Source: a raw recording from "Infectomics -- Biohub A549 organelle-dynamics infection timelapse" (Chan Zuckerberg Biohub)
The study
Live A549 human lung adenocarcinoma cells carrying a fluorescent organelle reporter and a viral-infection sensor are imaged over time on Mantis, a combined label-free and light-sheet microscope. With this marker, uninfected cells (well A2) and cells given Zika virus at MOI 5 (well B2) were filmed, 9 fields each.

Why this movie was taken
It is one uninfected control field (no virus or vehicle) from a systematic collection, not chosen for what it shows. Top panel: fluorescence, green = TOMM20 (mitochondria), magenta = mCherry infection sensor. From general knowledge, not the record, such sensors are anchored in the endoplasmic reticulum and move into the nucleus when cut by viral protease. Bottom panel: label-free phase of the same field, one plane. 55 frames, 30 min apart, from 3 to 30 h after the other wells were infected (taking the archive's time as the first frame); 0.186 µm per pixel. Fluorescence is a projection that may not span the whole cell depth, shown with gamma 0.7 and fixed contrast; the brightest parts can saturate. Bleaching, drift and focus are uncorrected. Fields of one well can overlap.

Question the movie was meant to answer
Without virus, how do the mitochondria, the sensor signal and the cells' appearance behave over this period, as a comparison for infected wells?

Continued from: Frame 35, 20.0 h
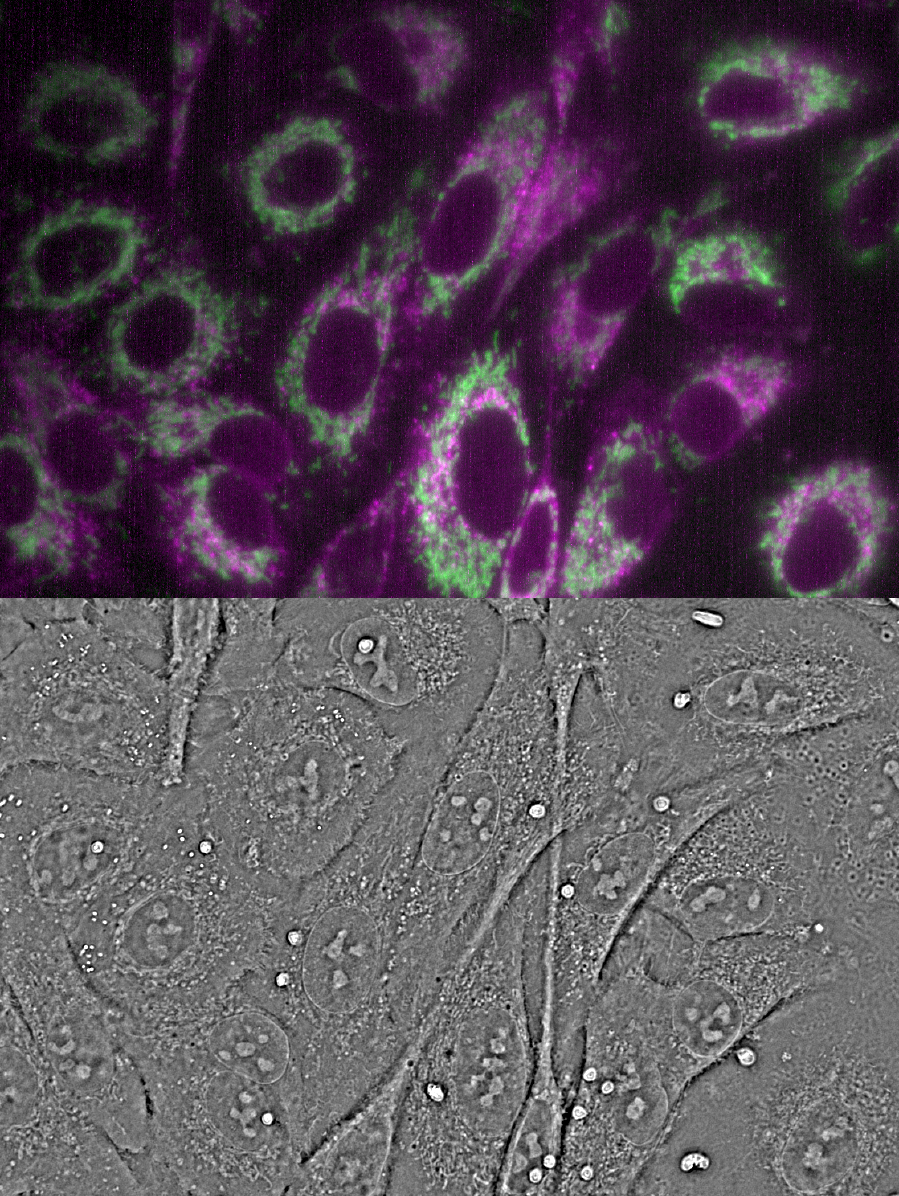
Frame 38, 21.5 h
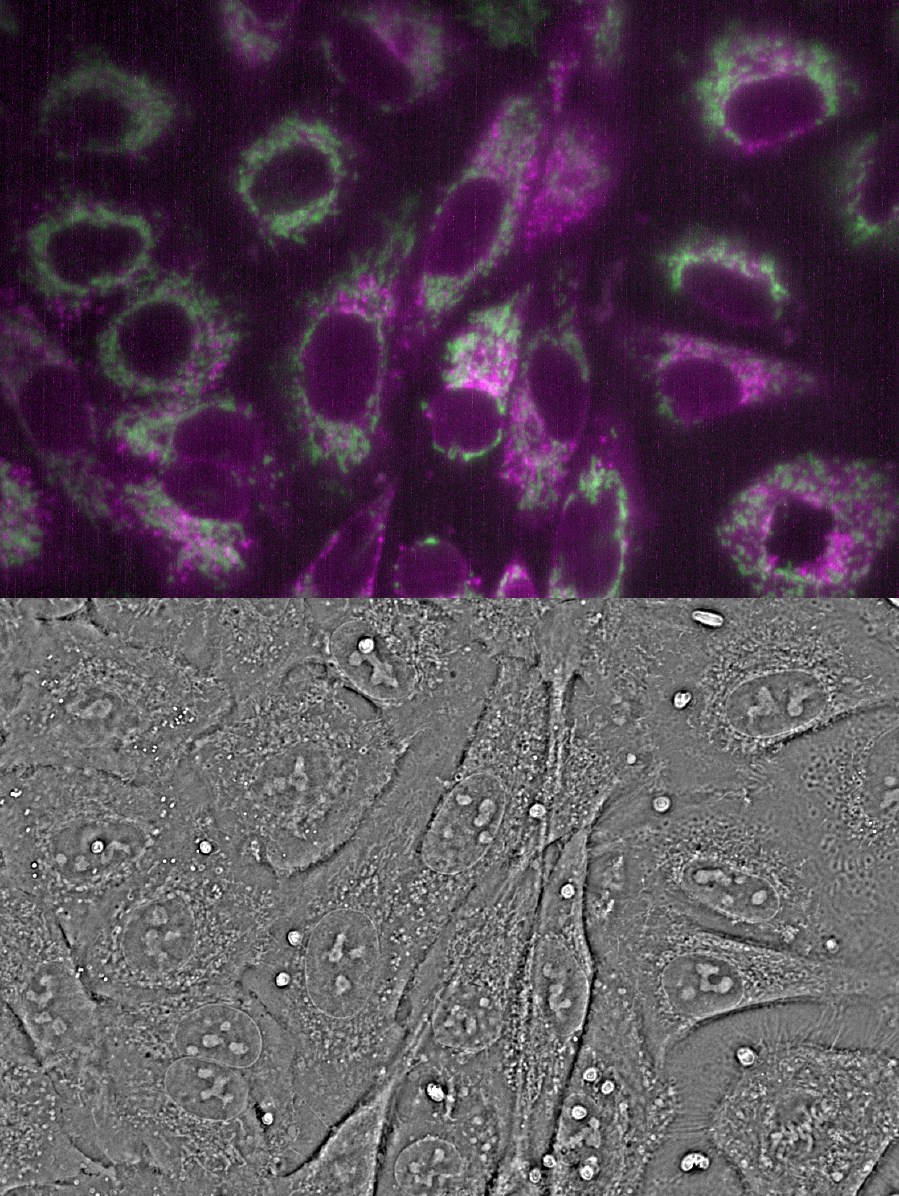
The large cell near the lower centre divides, and another, at lower right, enters mitosis. At 20.5 h the first cell's mitochondria are short pieces and the sensor haze at its centre has fallen to about a third; by 21.0 h two daughters surround small dark centres about 16 µm apart. By 21.5 h these are nucleolated nuclei about 30 µm apart, and their haze has returned to its earlier level. Probably the haze includes diffusible nuclear sensor, dispersed at envelope breakdown and re-imported, rather than only leakage or blur.

The upper daughter's puncta cluster on the pole side of its chromosomes, then lie among mitochondria there, supporting lysosome regrouping near the centrosome. The lower-right cell still has a hazy nucleus at 21.0 h; by 21.5 h phase shows no envelope but condensed chromosome-like strands in a dark centre.

Between them, the steering cell carries its nucleus about 24 µm further downward. No cell visibly dies.

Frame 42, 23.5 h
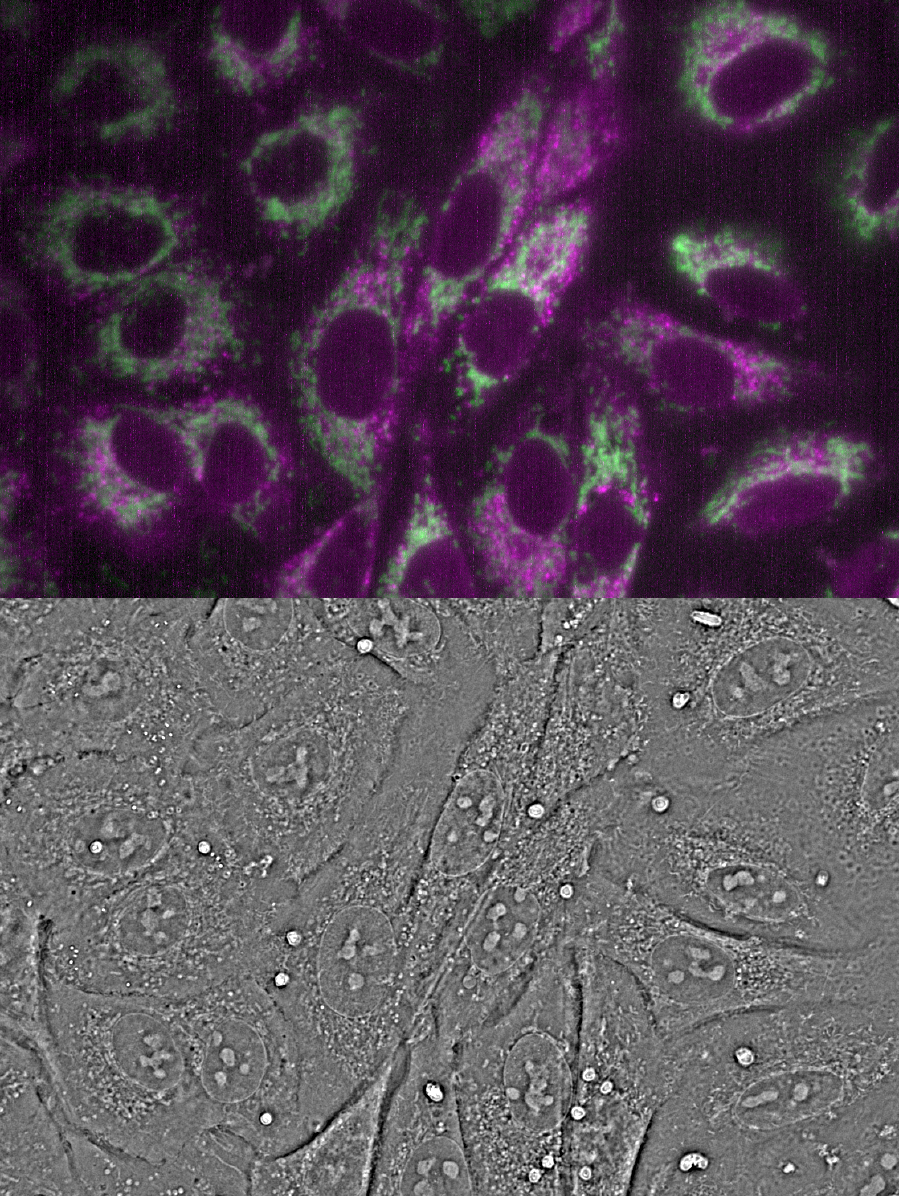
The lower-right cell completes mitosis fast: condensed chromosomes at 21.5 h give way by 22.0 h to a daughter with a small, refilling nucleus, its sister at the field edge. Sensor haze, which had fallen to under a third, returns as that nucleus forms, again supporting nuclear re-import. By 23.5 h the nucleus has roughly doubled in length and shows nucleoli. Mitochondria shift from an encircling ring of short pieces to long threads along one side, probably through post-mitotic fusion and spreading along rebuilt microtubules.

The lower-centre sisters separate from about 30 to 44 µm. The upper one's nucleus does the travelling, its main mitochondrial mass leading and a smaller cluster trailing. Beside it, the steering cell moves about 20 µm the opposite way, fastest before 22.0 h, as its tapered rear retracts.

At lower left, the two stacked nuclei swing side by side with mitochondria between them. They came from two separate cells, one a daughter of the 15 h division and one its older neighbour, so these are most likely two cells pressed together or overlapping, although no boundary is clear. No cell visibly dies.

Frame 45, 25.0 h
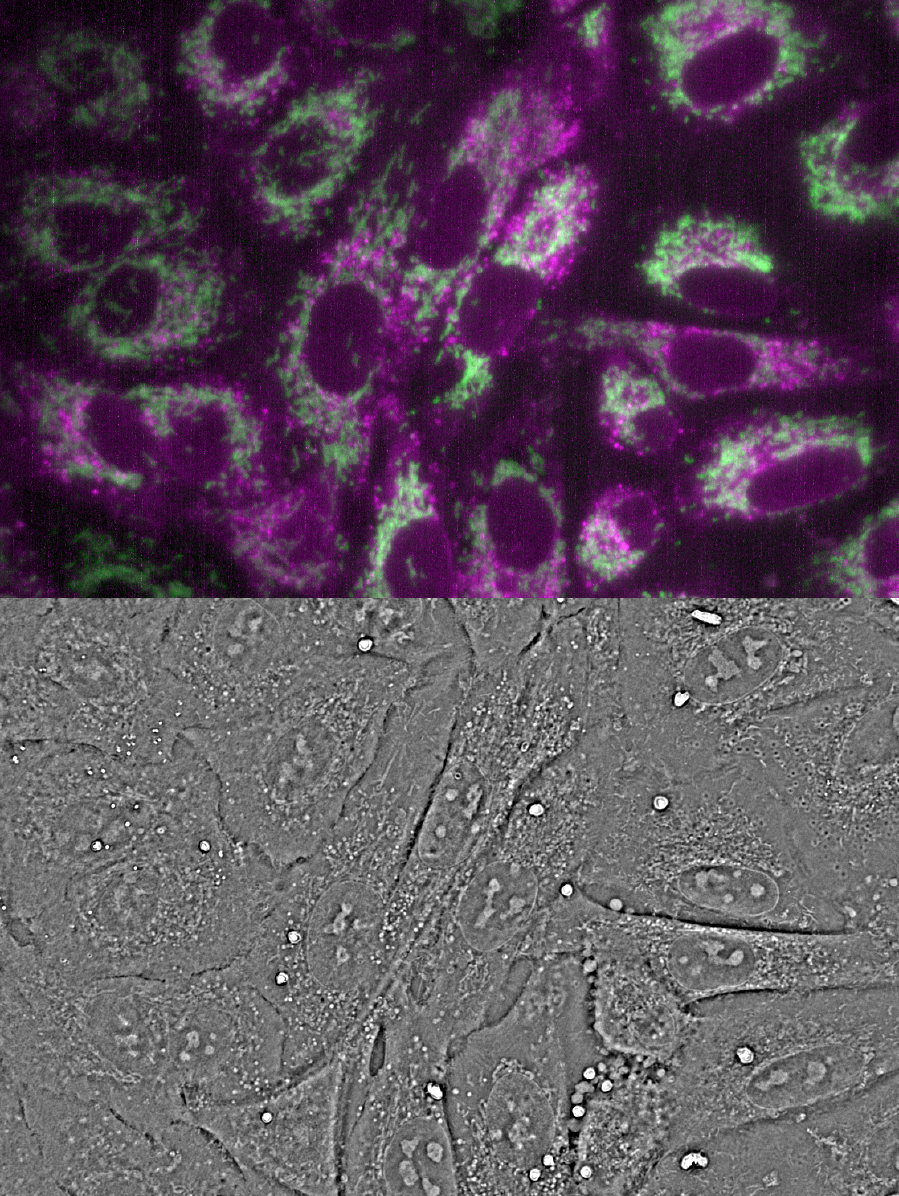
A slender cell near the lower edge divides, and at 24.0 h its sensor puncta lie at roughly both ends of the coming division axis. At 23.5 h it still has a hazy nucleus with mitochondria massed on one side. By 24.0 h it has contracted, the nuclear outline is gone, and its mitochondria are short pieces around a dark centre, with bright puncta clusters on opposite sides. By 24.5 h two daughters lie about 20 µm apart, on an axis within some 30° of the line between those clusters, with blebs between them. This could reflect lysosome gathering near spindle poles, probably by dynein, but one daughter then holds puncta on the side facing its sister, so polar gathering is not maintained there, and neither lysosomes nor centrosomes are labelled.

By 25.0 h each daughter has a small, sensor-filled nucleus, with mitochondria mostly on the outer side. Both stay compact and granular in phase, so their spreading lags behind nuclear rebuilding.

Beside them, a neighbour stretches into a spindle, its mitochondria and puncta extending beyond both ends of the nucleus. The paired lower-left nuclei remain together beneath one mitochondrial arch, but as they began in separate cells this need not mean a shared cytoplasm. Interphase sensor haze stays low; no cell visibly dies.

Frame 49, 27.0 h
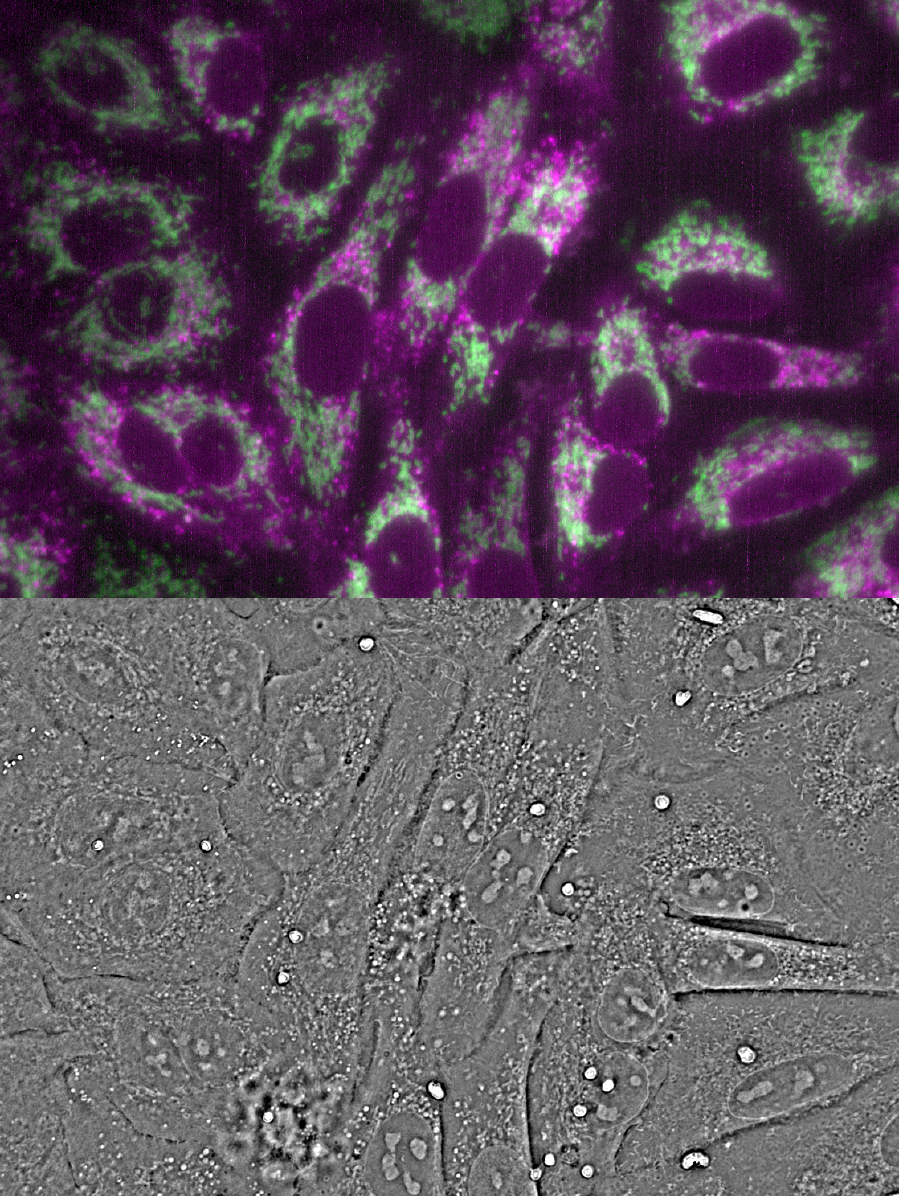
The newest sisters now catch up in shape with their already rebuilt nuclei. By 26.0 h both have flattened, and by 27.0 h their nuclei have widened from about 7 to 12 µm and show nucleoli, with sensor haze near neighbours' levels. Mitochondria lengthen alongside each nucleus, probably as microtubules spread. Unlike earlier sisters, these keep their nuclei about 16 µm apart, perhaps because neighbours leave little room.

At lower left, the paired nuclei draw together until they touch, inside one mitochondrial ring. Since they began in separate cells, close overlap is the simplest reading; fusion would be needed to make one binucleate cell, and no boundary or its loss is seen.

Beside them, one cell probably dies. It is the formerly elongated left cell, now a triangular, sensor-rich body with few mitochondria, whose own nucleus is still visible at 25.0 h but indistinct by 26.0 h. Between 26.0 and 26.5 h its spread outline vanishes and much of its sensor signal leaves the plane, while a lumpy mass about 18 µm across appears in its place in phase and persists at 27.0 h. Collapse and blebbing above the projection fits, but material settling from above as the cell moved off remains possible.

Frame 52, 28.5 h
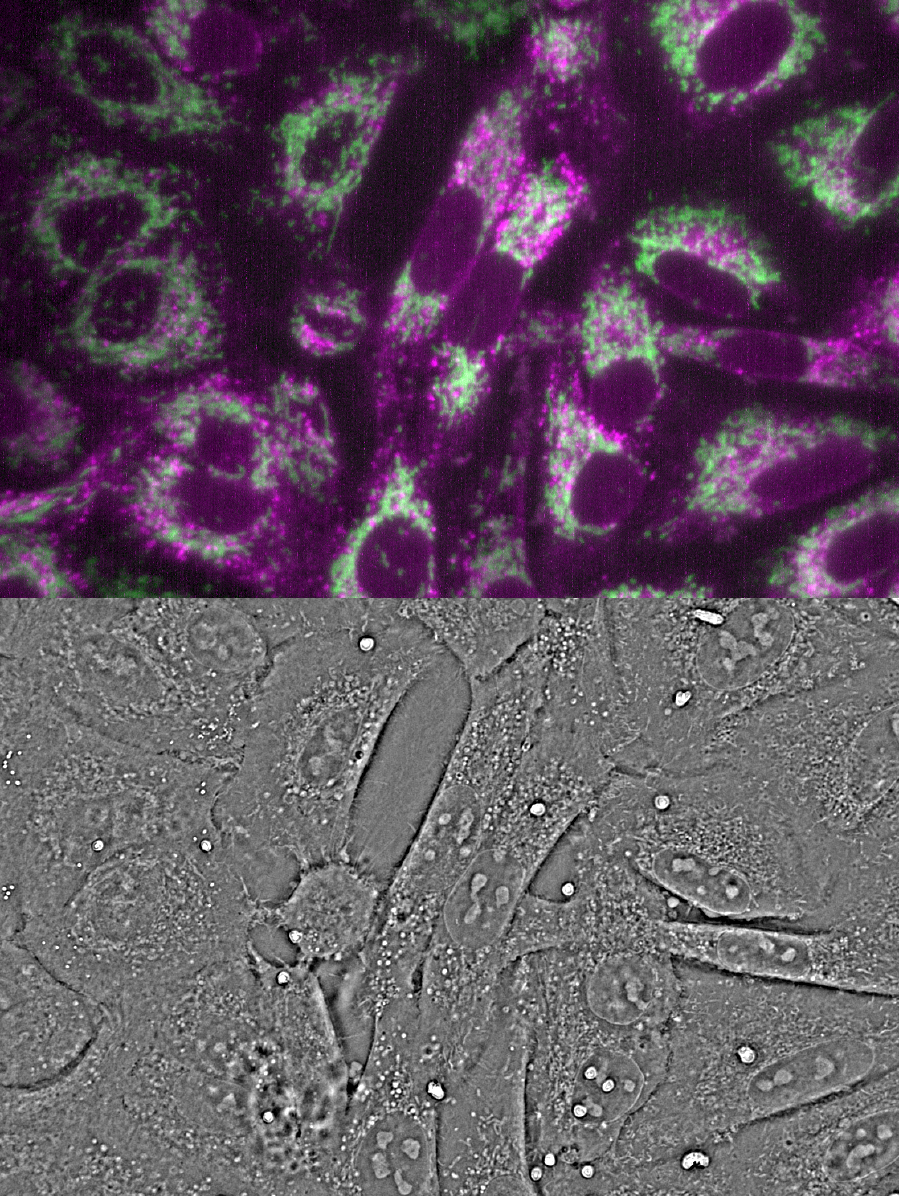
The elongated left-centre cell divides, and its nucleus is lost before its shape changes. At 27.5 h the sensor haze and phase outline of the nucleus have gone, while threadlike mitochondria still stretch far above and below a dark centre. This again suggests that nuclear sensor disperses when the envelope breaks down. Cortical contraction then probably outruns adhesion by its neighbours: by 28.0 h the cell is a compact dome with shortened mitochondria, and its withdrawn upper end has bared a strip of substrate about 44 µm long. By 28.5 h two mitochondrial masses lie about 17 µm apart along the mother's long axis. The upper, fibre-fringed daughter has mitochondria and puncta flanking a narrow dark band, probably compact chromosomes or a nucleus not yet refilled; the lower one's nucleus is unclear.

The paired lower-left nuclei turn from side by side to stacked within one mitochondrial ring, as two closely overlapping cells can. The lumpy mass persists, less distinct at 28.5 h, now two hours after it appeared; that is far longer than any mitosis here, so a rounded dividing cell is unlikely and a dead cell or its fragments more so. Interphase nuclear haze stays low.

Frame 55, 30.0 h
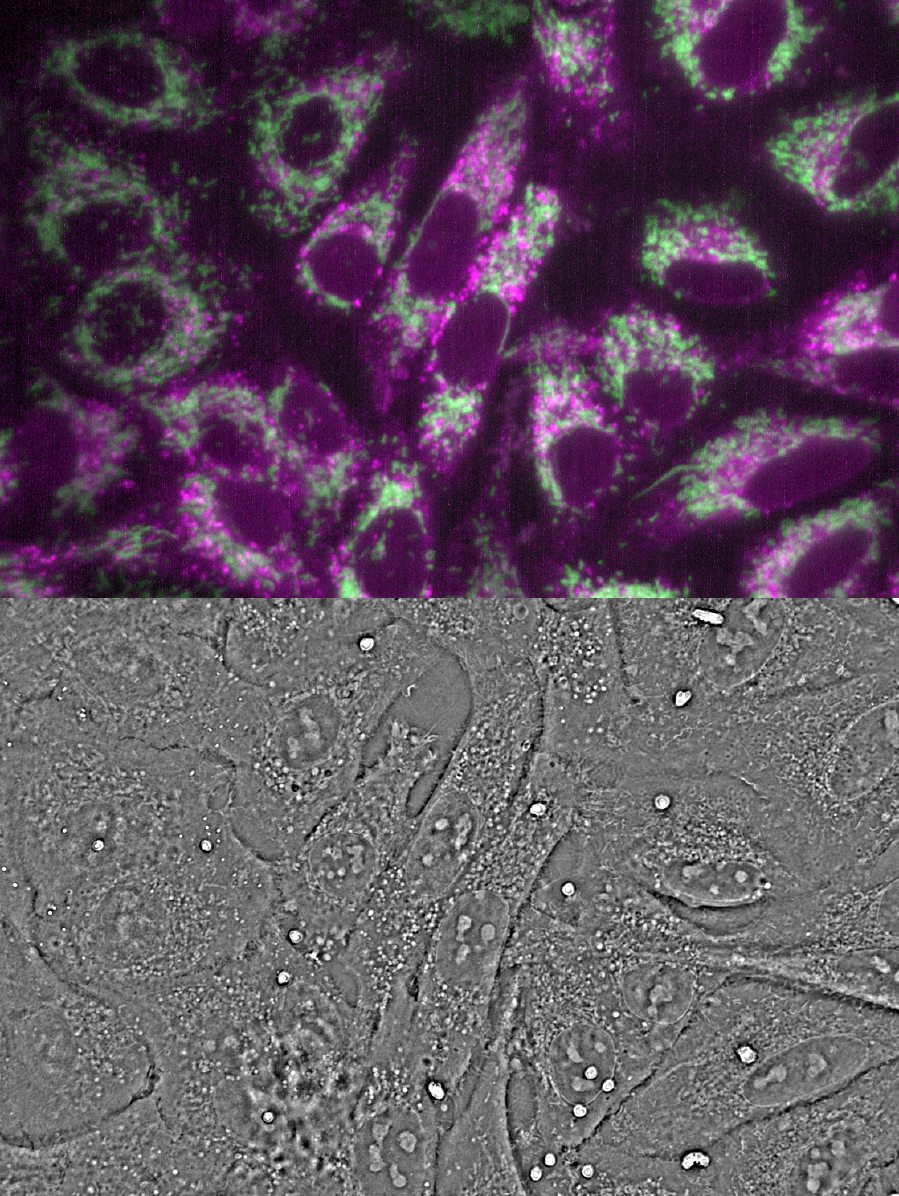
The left-centre division completes within half an hour, and its daughters rebuild their nuclei quickly. By 29.0 h sensor haze fills the upper daughter's former dark band and a nucleus appears in the lower one. The upper nucleus, about 11 µm wide by 30.0 h, moves about 11 µm up toward the bared strip. Its mitochondria and puncta extend ahead, and a ruffled sheet, probably its own lamella, covers much of the strip.

The right-hand spindle carries its nucleus about 18 µm away, leaving a thinning tail. The paired lower-left nuclei separate slightly beside different mitochondrial crescents, as expected of two overlapping cells. The lumpy mass persists.

Over 27 h, this uninfected field shows repeated division and migration, one brief episode of mitochondrial rounding and one probable death. Interphase mitochondria remain threads and rods, but resolved segments are about a quarter shorter than at the start, and sensor signal is about 30% brighter with more puncta. Nuclear sensor disperses and refills around mitosis without sustained strong accumulation. Infected wells should be judged against that dynamic baseline.

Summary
A549 cells form an adhesive epithelial sheet whose members keep crawling and dividing. Actomyosin contraction and adhesion release probably drive the repeated cycle of stretching, tail retraction and nuclear advance (4–10 h, 18–30 h). Mitochondria travel with each cell, drawn into strands in tails and massed beside nuclei, probably along microtubules. One cell's mitochondria briefly rounded at 5 h and were filamentous again by 6 h.

After a division at 6.5–7 h and a probable one at 9 h, divisions cluster at 10.5–15.5 h and recur at 20.5–22, 24–24.5 and 27.5–29 h. Each dividing cell usually rounds onto retraction fibres and shortens its mitochondria around a dark centre; some lose the nucleus while still spread (11, 27.5 h). Its daughters typically flatten and rebuild nuclei within about an hour, with mitochondria lengthening over the next hours. Vigorous blebbing at 12.5 h belonged to a division. Local gaps opened and were largely filled. One cell probably died at 26.5 h, when its spread outline gave way to a lasting lumpy mass. A pair of touching lower-left nuclei came from two separate cells, so it is not evidence of a binucleate cell.

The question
The movie answers this partly: clearly for behaviour, with cautious measures of signal. Without virus, TOMM20 mostly marks perinuclear threads and rods (3, 8, 13.5 h), shortening at mitosis (21.5 h). By 30 h resolved segments average about 3.1 µm, against 4.1 µm at 3 h, and mean sensor signal is about 30% higher with more puncta; two other fields of the well change the same way, so this belongs to the control baseline. Focus, crowding, ageing culture or light exposure could contribute. TOMM20 brightness dips in mid-movie and recovers by 26–30 h, in step with those fields, so it probably reflects imaging. Sensor stays mainly cytoplasmic; its weak nuclear haze varies between cells, passes from mother to daughters and disappears temporarily in mitosis. No interphase nucleus becomes strongly sensor-filled, whereas many do in a Zika-infected field viewed for comparison. Cells stay largely spread, and rounding usually means division. Uncorrected bleaching and focus, limited depth and possibly overlapping fields prevent firm trends or a death rate.

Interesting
1. Nuclear sensor haze drops to a half or a third around envelope breakdown and refills in daughters (11–12, 20.5–22, 27.5–29 h), while neighbours' nuclei keep theirs. A diffusible nuclear pool is likely, perhaps uncleaved leakage or background cleavage; I am confident of the timing, less of the source. Test with a chromatin marker, nuclear photobleaching and an uncleavable sensor.

2. Sensor puncta gather on opposite sides of a dividing cell (24 h) and beside daughter nuclei (14.5, 21 h), though one daughter at 24.5 h holds them facing its sister. They may be lysosomes holding mCherry, since such red proteins resist lysosomal proteases (PMC10085801), partitioned by spindle poles. Confidence is modest, since aggregates could do the same. Test with LAMP1 and centrosome markers, with and without dynein inhibition.

3. One nucleus crosses a thin bridge of cytoplasm, about 30 µm, mostly within an hour (15–16 h), to join mitochondria already beyond it. Organelles may lead while the nucleus is pulled or squeezed through. The movement is clear, the mechanism a guess. Test with membrane and myosin reporters, faster imaging, and myosin inhibition or disruption of nucleus–cytoskeleton links.

